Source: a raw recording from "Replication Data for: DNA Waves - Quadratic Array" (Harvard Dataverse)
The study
Cell-free polymer physics. Solutions of purified, fluorescently stained DNA are driven by pressure through a microfluidic channel containing a square array of fixed micropillars and filmed. Across the collection, DNA length (1 to about 166 kbp), concentration, buffer and pressure vary, to see how each affects the DNA solution in the array. Nothing is alive or enzymatically active.

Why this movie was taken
It is one of a pressure series (other listed recordings: 41, 522, 622 and 1500 mbar) with phage lambda DNA (48.5 kbp), 100 ng/uL in 5x TE with beta-mercaptoethanol (inferred 3%). Nominal pressure here is 800 mbar; when it was switched on or off is unknown. Single-panel widefield fluorescence, 10x, mid-array (inferred). Grey is DNA-bound dye (YOYO-1 per the paper); brightness roughly follows local DNA amount and illumination. Pillars (pitch about 18 µm) and walls are dark. Scale about 1.60 µm/pixel (inferred). 225 consecutive raw frames, 21.0 ms apart, 19 ms exposure, 27.62 to 32.33 s of a 60 s recording. Contrast is fixed within this movie (gamma 0.8) and not comparable with others. Single molecules are not resolved; flow direction along the channel is unrecorded, and fluid can pass several pillars between frames. The excerpt was not chosen for its content and may be uneventful.

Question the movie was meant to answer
At this pressure, how is DNA fluorescence distributed among the pillars, and does that distribution change over time, and if so how?

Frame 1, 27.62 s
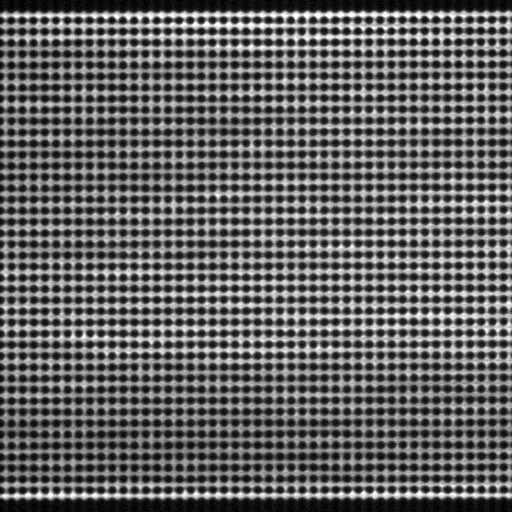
The system is a crowded solution of lambda DNA, a long, flexible polymer, pushed by pressure through a square lattice of fixed pillars. No cells or enzymes act here, so any change in distribution must come from flow and polymer mechanics. Each molecule is about 16 µm long when stretched but rests as a coil roughly a micrometre across. At 100 ng/µL the coils should just about overlap (four times this is about four times overlap in a related study, PMC10893274). Flow past pillars shears and stretches them, and they pull back like springs. When stretching outpaces relaxation, this elasticity can destabilise even slow, inertia-free flow. The experiment asks whether 800 mbar does so.

At this moment DNA fills the whole array, with no empty zones or large, sharply bounded concentrated bands. Stain is strongest in the open lanes and weaker in the gaps between successive pillars of a row. Pillar shading explains part of that, but the gaps are darker here, relative to the lanes, than in the 41 mbar recording, so they are probably depleted of DNA. In about half the gaps the DNA-poor line sits clearly nearer one lane than the other, on the same side for several pillars in a row and usually on the opposite side in the next row. That order suggests coupled flow between gaps rather than random patchiness. Faint streaks a few pillars long also lie in the lanes. One frame cannot show whether either pattern moves.

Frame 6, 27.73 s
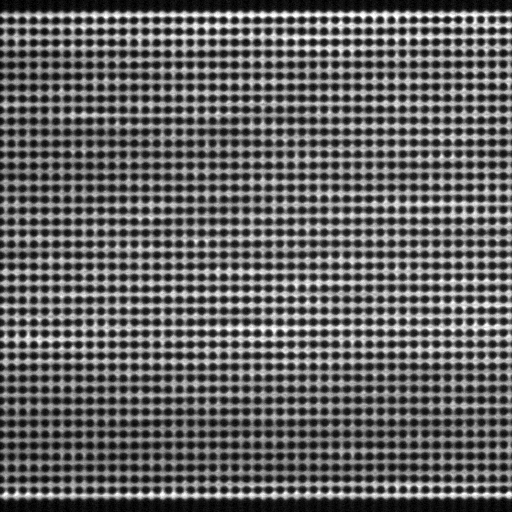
The DNA solution is flowing, and its fine pattern changes in two ways within a tenth of a second while the average filling of the array hardly changes. In the lanes, the enriched streaks seen at 27.62 s do not persist in place and new ones occupy other lanes. Enriched patches shift along the lanes by roughly nine pillars per frame, all the same way, about 8 mm/s, so DNA-rich fluid is being swept through rather than held on pillars.

In the gaps between successive pillars, the DNA-poor lines move sideways. About half of those displaced toward one lane at 27.62 s have crossed to the other side by 27.73 s, while neighbouring rows remain mostly opposite. This is probably motion of sheltered fluid in the gaps, and elastic stress is a likely driver, but so short an interval cannot rule out uneven DNA arriving from upstream.

No sharp-edged band or depleted zone forms. The lanes along one side wall and below mid-channel stay slightly brighter, possibly from illumination.

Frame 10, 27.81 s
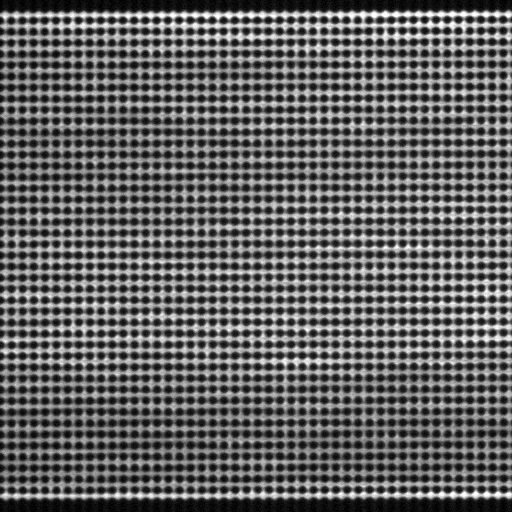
The DNA-poor lines in the gaps are swinging from side to side while DNA streams past in the lanes. By 27.81 s the arrangement seen at 27.62 s is largely reversed: lines that lay toward one lane now tend to lie toward the other, about half a swing in 0.19 s. Along each row the downstream gaps change side first, so the pattern of displacement has stepped about three pillars against the flow since 27.73 s. Inertia is an unlikely cause, because at about 8 mm/s past 18 µm pillars in a watery fluid the Reynolds number is only around 0.1 or less. Stretched DNA storing and releasing tension is the better candidate.

In the lanes, a new enriched run lies near the lower edge of the brighter zone below mid-channel, where a weaker stretch lay roughly ten pillars upstream one frame earlier. This fits arrival by flow, since diffusion could not gather DNA over that distance in 21 ms. Each molecule in a lane passes a pillar about every 2 ms. Isolated lambda DNA in watery buffer takes roughly 0.1 s to recoil, so molecules probably stay partly stretched from pillar to pillar, though that is not resolved here.

No sharp-edged band or depleted zone has formed at the scale of many pillars.

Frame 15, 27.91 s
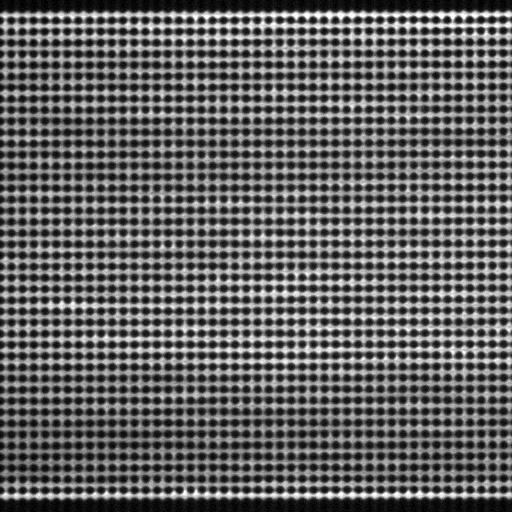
The gaps keep swinging: by 27.91 s the DNA-poor lines are largely reversed from their positions at 27.73 s, again about half a swing in a little under 0.2 s, and neighbouring rows remain mostly opposite. When the poor lines on the two sides of a lane move apart the lane is widened, and the next lane is squeezed, so the opposition between rows means lanes should pulse alternately. In other square arrays, DNA-poor regions form in these same gaps and the flow switches between left and right as paired vortices collect and shed DNA (PMC10893274). The same may happen here, but no vortex is resolved.

The enriched run from 27.81 s leaves only a short remnant in its lane 21 ms later and is gone by 27.85 s. Most enriched stretches last only one or two frames in place. By 27.91 s a new one lies in a lane below mid-channel. At nine pillars per frame, the 19 ms exposure would smear even a compact clump over about eight pillars, so streak length is not evidence that shear drew the DNA out. Patches only a few pillars long may include slower fluid, near the floor and roof or at gap mouths.

No sharp-edged band, large depleted zone or steady accumulation appears.

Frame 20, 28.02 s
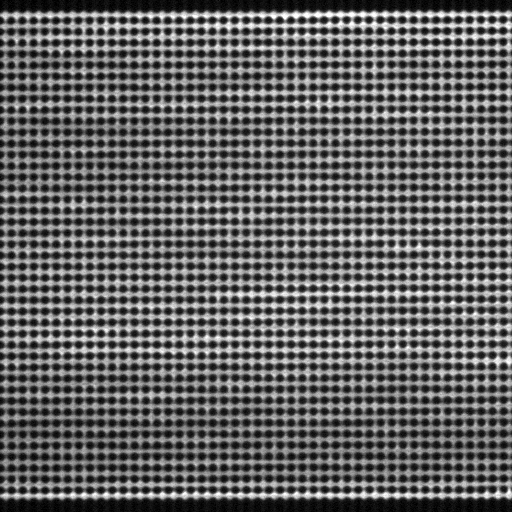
The DNA-poor lines have now had time for about one full swing since 27.62 s, so a cycle takes about 0.4 s, and at 28.02 s they are again largely reversed from 27.81 s. Their lateral travel is about 3 µm, a sixth of the pillar pitch, and it is confined to the gaps. The displacement forms a wave along each row, with about six successive gaps on one side before it changes. This is a local reorganisation, repeated throughout the array, rather than a passing parcel.

In the lanes, the short stretch below mid-channel at 27.91 s leaves its place by 27.94 s, and a similar one appears about ten or eleven pillars downstream in the same lane. This fits the general lane speed of roughly 8 mm/s. Its bright core spans only about four pillars, less than that speed should smear it, so the match for this single clump stays imperfect.

A lane nearby stays enriched in overlapping positions from 27.98 to 28.02 s, longer than most. It may be a long DNA-rich train, successive clumps following one path, or locally slower fluid; brightness cannot separate these. No sharp-edged band or emptied region has formed at larger scale.

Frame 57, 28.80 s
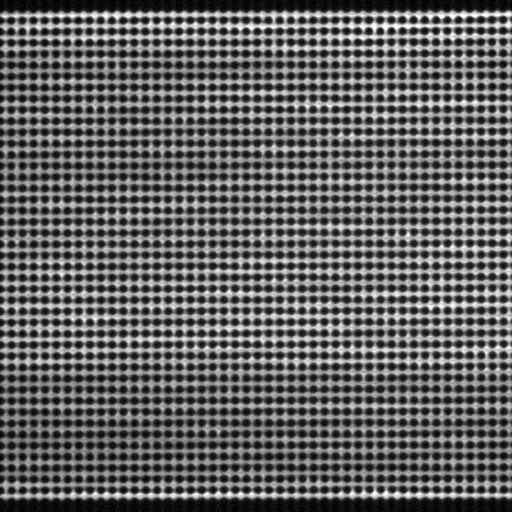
The gap oscillation continues through about two more swings in this 0.8 s with unchanged amplitude, so it looks like an established, sustained state rather than a growing one. At 28.80 s neighbouring rows are still mostly displaced in opposite directions. Over the same interval the lane flow refilled the view about seven times. A pattern that keeps its rhythm in the same gaps through those exchanges is hard to explain by uneven supply alone, so the gaps themselves probably generate it.

The lanes change faster. An enriched stretch of about seven pillars just below mid-channel at 28.55 s had cleared its place by 28.59 s, and by 28.80 s the richest stretches occupy other lanes. Their length and contrast do not visibly grow.

The broad zone below mid-channel stays brighter despite the exchange of fluid. Lamp pattern is an unlikely cause, because in other recordings of this series, framed on the same pillars, the brightness along the channel is similar but the steps between lanes lie elsewhere. A sustained DNA-rich stream fits better.

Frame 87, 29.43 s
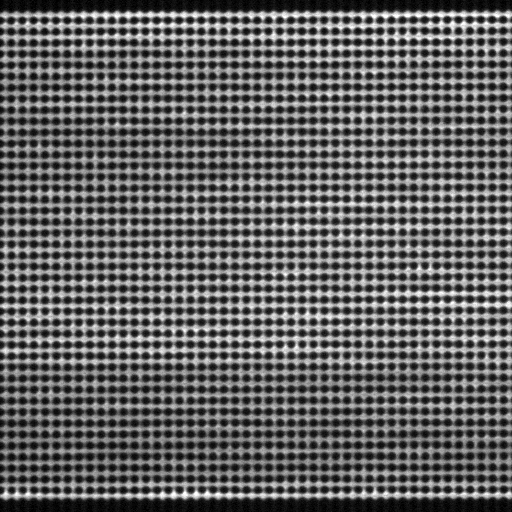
The DNA solution keeps oscillating in the gaps, through about one and a half swings in these 0.63 s, without growing or spreading into larger bands. No region empties, and the enriched stretches in the lanes do not lengthen or sharpen. A bright run present at 29.18 s had left its place by 29.22 s, and by 29.43 s another occupies a lane just below mid-channel.

A patch only about three pillars long sits just above it. Lane flow of about 8 mm/s would smear such a patch over about eight pillars in one exposure, so this DNA is probably slower. Its bright spots lie at the mouths of gaps between successive pillars, where fluid is probably sheltered. When a DNA-poor line swings toward one lane, DNA-bearing fluid may enter the other mouth of that gap, which would give just such a row of small bright spots. Lasting attachment to pillars has no support.

The broad brighter zone below mid-channel is unchanged.

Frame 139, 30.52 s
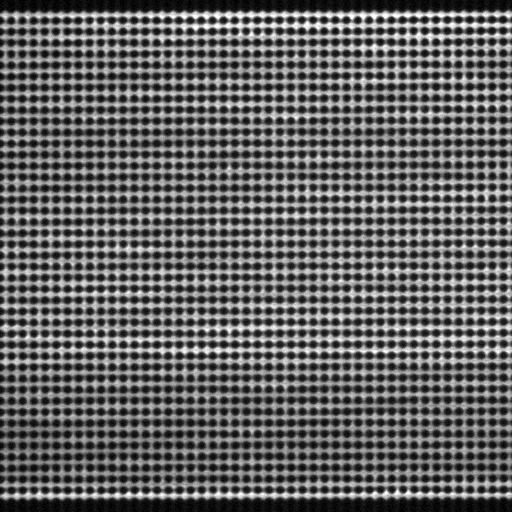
The DNA solution keeps streaming and its gaps keep swinging, nearly three more cycles in 1.1 s at the same amplitude and with neighbouring rows still mostly opposite. DNA fills every lane, and no sharp-edged band or emptied region forms at larger scale. Enriched stretches keep replacing one another: the run and compact patch of 29.43 s are gone, and by 30.52 s short runs lie in other lanes, some within the brighter zone.

That zone stays put, and on its lower-wall side it still fades over only two or three lanes. Widefield illumination usually varies more gradually, which also supports a sustained DNA-rich stream, though brightness alone cannot prove it. Such a stream could survive the trip, because lambda DNA diffuses sideways only a micrometre or so in a second, far less than the pillar pitch. If it is real, its steady edge suggests that the gap swings exchange little net DNA between lanes here.

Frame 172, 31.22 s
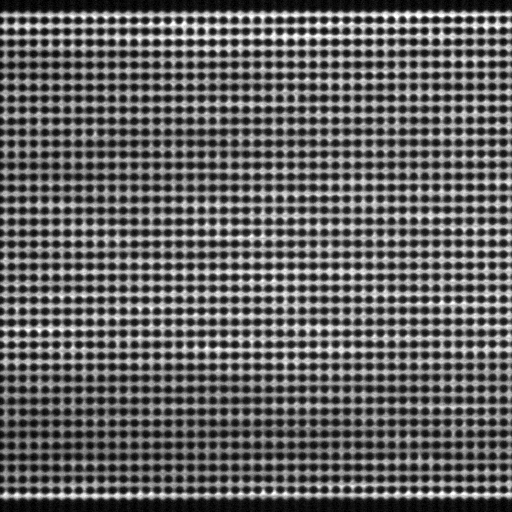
The gap oscillation goes on through nearly two more swings in this 0.7 s, with the same size and the same opposition between neighbouring rows, and nothing accumulates or empties at larger scale. If the cause is elastic, stress must build and release at a balanced rate. Enriched stretches in the lanes still come and go: a short run near mid-channel at 30.96 s has left its place by 31.03 s, and by 31.22 s other runs lie in the brighter zone, in lanes near the upper wall and in a lane near the lower wall.

The fade on the zone's lower-wall side stays within a lane or two of its earlier place. A sustained rich stream made of many small, passing DNA-rich parcels would look like this. The parcels are not confined to it, so small-scale unevenness is a general property of the flowing solution here, while the zone is probably set upstream.

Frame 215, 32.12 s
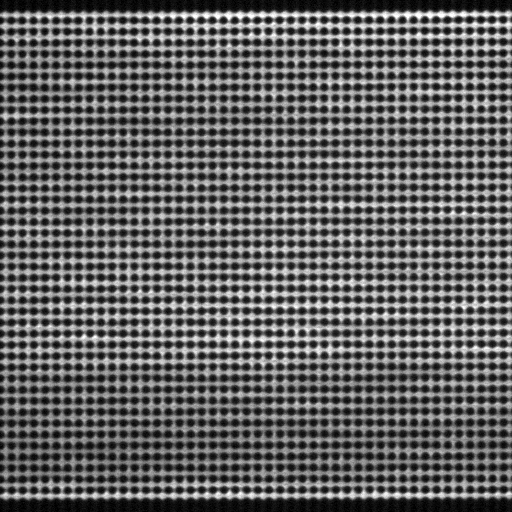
The DNA solution is still streaming while its gaps oscillate, a little over two swings in 0.9 s, with no change in strength. DNA fills every lane, and no sharp-edged band, emptied region or lasting accumulation appears. Enriched stretches keep turning over: a run above mid-channel at 31.91 s has left its place by 31.97 s, and the runs near the upper wall at 31.22 s have faded. By 32.12 s, other short runs of a few pillars lie in the lanes.

The brighter zone's lower fade stays within a lane or two of its earlier place, so the swings do not visibly blur it. Steady statistics therefore do not mean calm flow: the DNA-poor fluid in the gaps is in continual, organised motion. Lower-pressure recordings support a flow-driven cause, since the swing is absent at 41 mbar and only about half as large in a typical gap at 522 mbar. What this excerpt excludes is visible growth of large-scale DNA bands over about 4.5 s.

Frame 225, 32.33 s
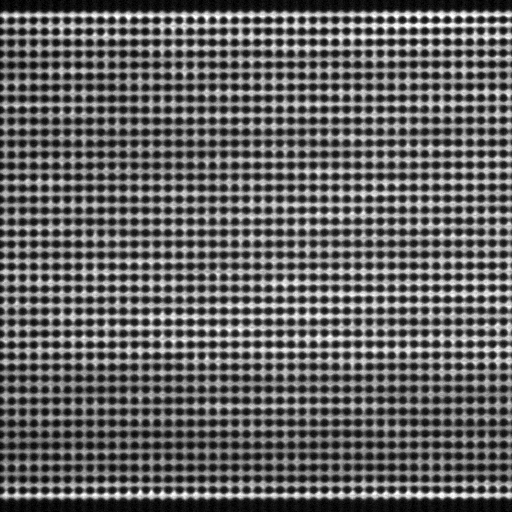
The DNA solution ends the recording in the same oscillating state. In this last 0.21 s the gap pattern makes about half a swing: roughly three quarters of the DNA-poor lines displaced at 32.12 s lie on the opposite side by 32.33 s, and neighbouring rows remain mostly opposite. In the lanes, the short run just above mid-channel at 32.12 s has left its place by 32.16 s, and a run of about six pillars near the lower edge of the brighter zone at 32.29 s has cleared its place by 32.33 s, when a similar run lies further downstream in that lane. Every lane stays filled and the zone keeps its place.

The time available for a slow instability needs care. Isolated coils recoil in about 0.1 s, but 1.43 s is the lambda relaxation time used in related array work (PMC10893274). By that measure the excerpt spans only about three relaxations, so very slow build-up cannot be excluded.

So at 800 mbar DNA is broadly even at large scale, with brief enrichments carried along the lanes and a sustained, coordinated side-to-side oscillation in the gaps. Its onset preceded this excerpt.

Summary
Pressure drives lambda DNA, near its overlap concentration, past the pillars, where shear and extension probably stretch molecules that then recoil, making the solution elastic. From 27.62 to 32.33 s DNA fills every lane, and no sharp-edged band or emptied region forms at the scale of many pillars. Enriched stretches in the lanes, mostly two to seven pillars long, usually clear their place within one or two frames, because flow sweeps them along at about 8 mm/s.

The main event lies in the gaps between successive pillars. In every gap measured, the DNA-poor line swings about 3 µm from side to side, about 2.5 times per second, at constant strength throughout. Neighbouring rows swing in opposite directions, and along a row the swing forms a wave about 13 pillars long whose downstream gaps switch first, so its crests step against the flow at about 0.6 mm/s. The swing is absent at 41 mbar, about half as large in a typical gap at 522 mbar, and intermediate at 622 mbar. With a Reynolds number around 0.1 or less, this is probably an elastic instability generated in the array. A brighter zone below mid-channel persists throughout.

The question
The movie answers this largely. DNA is broadly even, strongest in the open lanes and weaker in gaps between successive pillars, more so than at 41 mbar, with a steady brighter zone below mid-channel (compare 27.62, 28.80 and 32.33 s). It changes on two time scales: enriched stretches turn over within tens of milliseconds (28.55 to 28.59 s; 32.29 to 32.33 s), and the DNA-poor lines swing with a period near 0.4 s (largely reversed between 27.62 and 27.81 s, and between 32.12 and 32.33 s; whole kymograph). Neither grows over 4.7 s. The oscillation strengthens with pressure between 41 and 800 mbar, but the exact threshold, its start in this recording and the mechanism remain unanswered, because flow inside the gaps and molecular stretching are not measured.

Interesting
1. The gap swings are coordinated across the array. Neighbouring rows move oppositely, so lanes should widen and narrow in turn, and downstream gaps lead upstream ones. In other square arrays at higher DNA concentration, DNA-poor regions form in these gaps, paired vortices collect and shed DNA, and flow switches left and right (PMC10893274). The swing here may be a weaker form of that state. The order of switching does not by itself show which way the cause travels, because groups of swings seem to drift slowly downstream. I am confident of the motion, moderately of the elastic cause. Test: tracer beads at higher magnification, and short DNA at matched viscosity and flow speed as a weakly elastic control.

2. The brighter zone fades over only two or three lanes and stays sharp beside swinging gaps. In other recordings of the series, framed on the same pillars, the steps between lanes lie elsewhere while brightness along the channel repeats, so fixed illumination is unlikely and a DNA-rich stream set upstream is likelier. If so, the swings pass little net DNA between lanes. Confidence is moderate. Test: image uniform free dye, or feed two colours of DNA side by side.

3. Compact bright patches sit at gap mouths (29.43 s), too short for the lane speed. DNA-bearing fluid may enter one mouth as the poor line moves to the other. Lanes are also slightly brighter when the poor lines beside them part, though blur could contribute. Confidence is low to moderate. Test: sub-millisecond strobed exposures with sparse, differently labelled DNA.

